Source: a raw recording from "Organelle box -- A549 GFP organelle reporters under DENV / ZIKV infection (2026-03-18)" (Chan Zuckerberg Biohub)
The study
Live A549 human lung adenocarcinoma cells, each well carrying one of six GFP-tagged organelle markers, were imaged in 3D every 6 h on a spinning-disk confocal in two uninfected wells, one Dengue virus well and one Zika virus well. With this marker there are 16 uninfected, 9 Dengue and 8 Zika fields; fields of one well may overlap and are not independent replicates.

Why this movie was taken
It is one uninfected control field (well B5) in a collection made to compare organelles with and without infection; it was not chosen for what it shows. Left: GFP-tagged ATP1B3, a plasma membrane marker, as a maximum projection that may not span the cells' whole depth; gamma 0.7, fixed contrast, brightest parts can saturate. Right: label-free phase, one plane, reconstructed from brightfield. Both panels show the same field; 0.353 µm per pixel. Only 4 frames, at 0, 6, 12 and 18 h after the first, so cells can move, divide or detach unseen between frames. No virus was added here, and no correction for bleaching, drift or focus.

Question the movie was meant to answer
Without virus, how do the ATP1B3 signal and the cells' shape, number and position compare across the 18 h, as a baseline for the infected wells?

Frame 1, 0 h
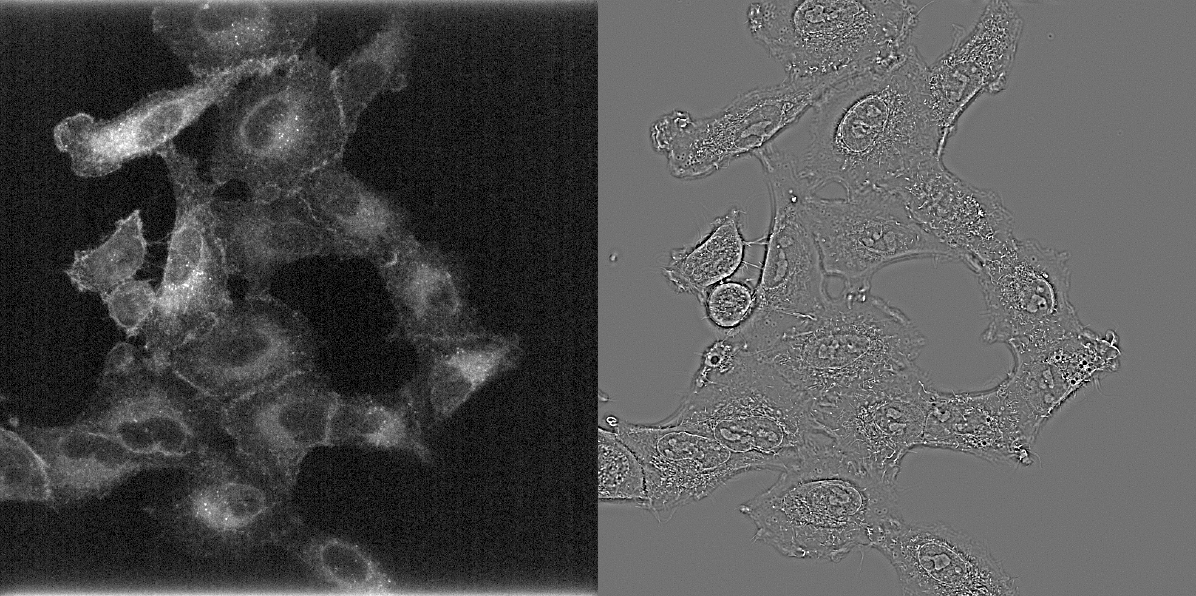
These A549 cells, lung carcinoma cells of alveolar epithelial type, carry GFP on ATP1B3, the β3 subunit of the Na⁺/K⁺-ATPase. In other work, β subunits pair with the catalytic α subunit in the ER, help it fold and leave for the Golgi, and accompany it to the plasma membrane, where the pump exports three Na⁺ and imports two K⁺ per ATP. The GFP therefore reports where the subunit is, not how fast the pump runs. This uninfected field will show how much ATP1B3 and cell behaviour vary over 18 h without virus.

The cells are subconfluent and mostly well spread, with nucleoli visible in phase, joined as an open network of about twenty around a cell-free gap. ATP1B3 lines free edges and several cell-cell contacts, as expected for the surface pool. It also forms a perinuclear haze, nuclear rims and puncta, probably subunit in the ER, Golgi and endosomes, although the thicker cell centre also adds signal. Brightness differs between neighbours, likely from unequal expression and cell thickness. At the left margin, a compact cell stays tied to its neighbour by thin membrane strands, beside a rounded one. The rounded cell could be entering or leaving mitosis, or weakly attached; one frame cannot decide.

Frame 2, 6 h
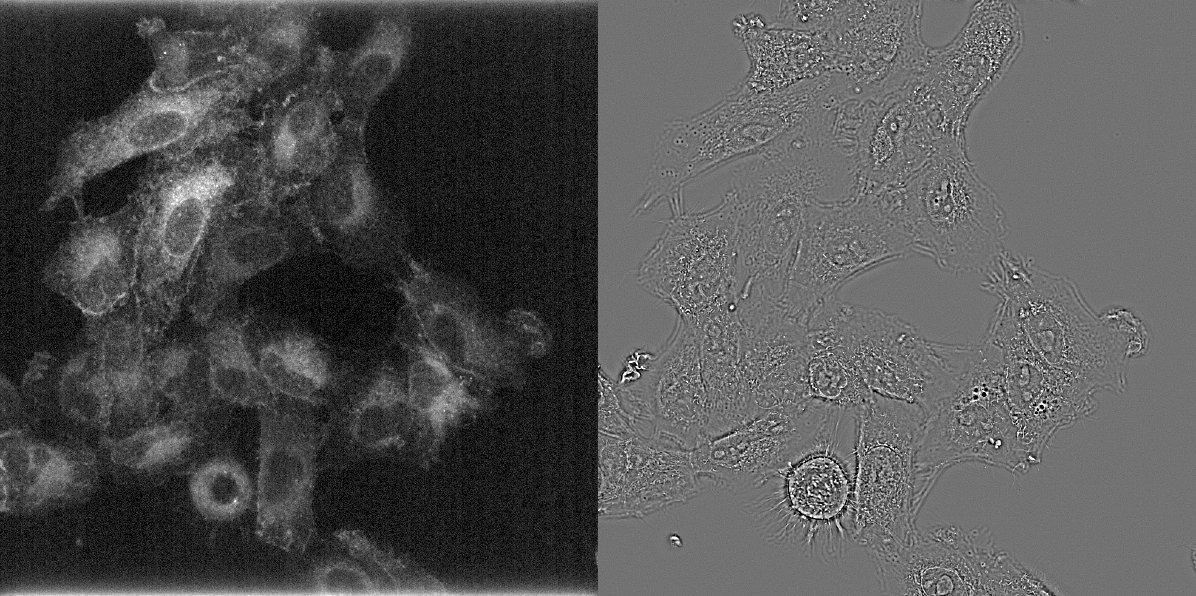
The uninfected cells migrate and spread, covering roughly 59% of the field against 52% before, and one has probably entered mitosis. Near the lower edge, about where a well-spread cell sat at 0 h, a cell is now round and held by radial retraction fibres. ATP1B3 forms a thick ring around a dark centre, fitting endomembranes pushed outward from the chromosomes and spindle. No metaphase plate is clear, and in other work detaching interphase cells also round up on retraction fibres (PMC10165398).

At the left margin, the compact and rounded cells are no longer recognisable; broad, flat cells occupy that area and much of the space beside it. The earlier rounded cell may have respread, but six hours leaves its identity and fate open. About 25 cells are now in view against 19, through division, entry from outside the field or both. The central gap persists, about a fifth smaller. On the far right, a cell extends a curled, ATP1B3-bearing ruffle into free space, probably driven by actin.

Several cells carry ATP1B3 haze as a cap on one side of the nucleus, as some already did at 0 h, perhaps secretory membranes. Contact lines look weaker, yet mean ATP1B3 signal over the cells is unchanged, so net bleaching is an unlikely cause; focus or membrane rearrangement could explain it, and loss of surface pump cannot be inferred.

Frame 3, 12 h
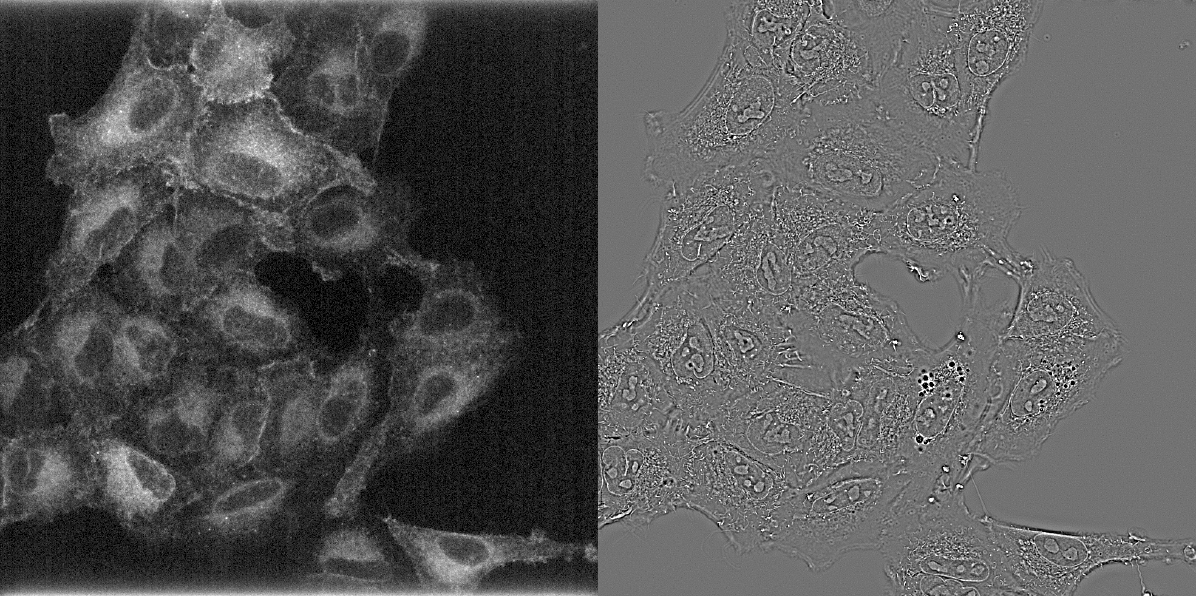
The uninfected sheet is closing up, as cells spread into free space and around each other and cover about two thirds of the field. The central gap has shrunk to about half its 6 h area, and thin cell processes now cross its right side, cutting off a smaller opening. The round cell near the lower edge is gone, and flat cells with broad lamellae cover its place. That fits mitotic exit and respreading, and closely paired nuclei just above could be its daughters, but no division was seen, so death or detachment remains possible.

The curled ruffle on the far right has given way to a broad, smooth edge. At the lower right, a cell not recognisable in that place at 6 h stretches a long process outward, probably migrating or drawn out by adhesion.

ATP1B3 again marks edges and contacts clearly, especially among the brightly labelled upper cells, arguging against a lasting loss of surface subunit after 6 h. Perinuclear caps persist, so a large internal pool is normal here. Two cells near the right side hold large round inclusions, perhaps lipid droplets or vacuoles. Similar ones were already in neighbouring cells there at 0 and 6 h, so they are a standing feature of some cells without virus and not a new response.

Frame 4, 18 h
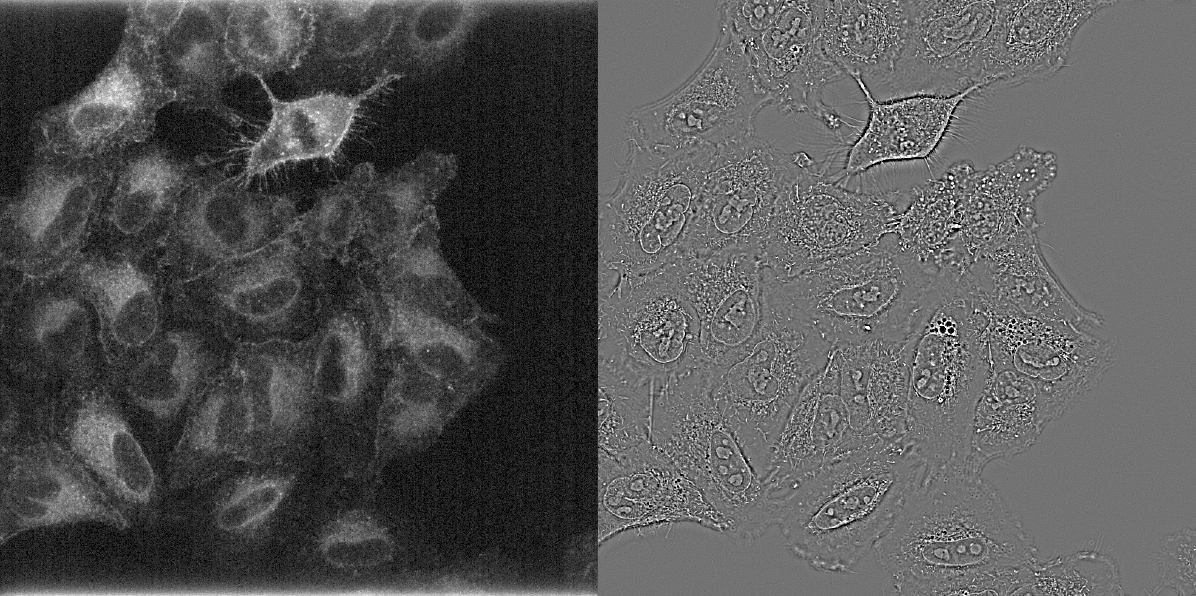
The uninfected sheet has sealed its central gap but has come apart higher up, where a cell has contracted and probably entered mitosis. Flat lamellae and cell bodies, dimly labelled for ATP1B3, now fill the old hole. Above it, an angular cell hangs from long tethers and many fine retraction fibres, perhaps the well-spread cell that held bright contacts there at 12 h; small openings lie beside it, and the space around it joins the free margin on the right. Its ATP1B3 outlines the surface and fibres, and clustered puncta flank a dark central bar. With no clear nucleus in phase, this fits a chromosome plate excluding membranes, with endosomes or Golgi fragments beside it; simple retraction remains possible. Its brightness partly reflects thickness and folded membrane, so it need not mean more pump.

Elsewhere, perinuclear caps and nuclear rims persist. Several contact lines are still distinct, though fewer edges stand out than among the bright upper cells at 12 h. The long-process cell at the lower right has retracted or left. Dark inclusions persist in one cell and are numerous in a neighbour. About 28 cells are in view and they cover some 71% of the field, so no widespread loss is evident: the baseline is continual remodelling with a net gain of covered area.

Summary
These A549 cells make ATP1B3, a Na⁺/K⁺-ATPase β subunit that, in other work, folds with the catalytic subunit in the ER and accompanies it to the plasma membrane. The GFP shows where the subunit is, not pump activity. At 0 h, spread cells form an open network around a central gap, with ATP1B3 on edges, contacts and puncta and around nuclei. By 6 h, cells have spread over the left side, one has formed a curled ruffle, and another is round with retraction fibres, probably mitotic. By 12 h, the round cell is gone, flat cells cover its place, the gap has about halved and edge ATP1B3 is clear again. By 18 h, lamellae and cell bodies fill that gap, while an angular, strongly labelled cell hangs from tethers beside new openings. Adhesion, actin-driven spreading and probably division reshape the sheet, while the perinuclear pool persists throughout.

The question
The movie answers this partly. All four frames show ATP1B3 at both the surface and around nuclei, and its mean signal over the cells shows no steady decline (about 27, 27, 33 and 27 grey units above background). Lines at edges and contacts are plainest at 0 and 12 h, but some stay distinct at 18 h, and three other uninfected fields do not share the same rise and fall. It is therefore variation in one field, perhaps from focus or from which cells are bright, and not a shared time course. Most cells stay spread, with isolated compact or rounded cells (0, 6 and 18 h). About 19, 25, 26 and 28 cells are in view, through division, immigration or both, and the covered area rises from about 52% to 71%; the other three uninfected fields also fill in. Positions change greatly: the gap shrinks slightly by 6 h, halves by 12 h and closes by 18 h. Six-hour gaps prevent tracking, and one field cannot represent all uninfected cells or show a difference from infection.

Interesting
1. A large ATP1B3 pool stays around nuclei, often as a one-sided cap (0–18 h). It could be Golgi, recycling endosomes or subunit awaiting assembly; in other work unassembled subunits stay in the ER (PMC8192048), so a Golgi cap would suggest assembled pump. Excess tagged protein or cell thickness could contribute. The pattern is clear, its identity uncertain. ER, Golgi and endosome markers, surface biotinylation and a cycloheximide chase would test it.

2. Cells near the right side contain large dark inclusions at every time, already at 0 h, and a second uninfected well has inclusion-filled cells too. They may be lipid droplets, vacuoles or lamellar bodies, since A549 cells have alveolar type II features. Their presence is fairly certain; inheritance within one lineage is a guess. Lipid and lysosome dyes with frequent imaging would distinguish these.

3. The probable mitotic cells differ: round at 6 h, angular and tethered at 18 h. Remaining adhesions might limit rounding, since mitotic cells forced to adhere strongly stay flat (PMC10165398), or the later cell may be earlier in mitosis or simply retracting. Confidence is low to moderate. DNA and integrin markers imaged every few minutes would test this and show whether ATP1B3 brightness follows membrane folding.

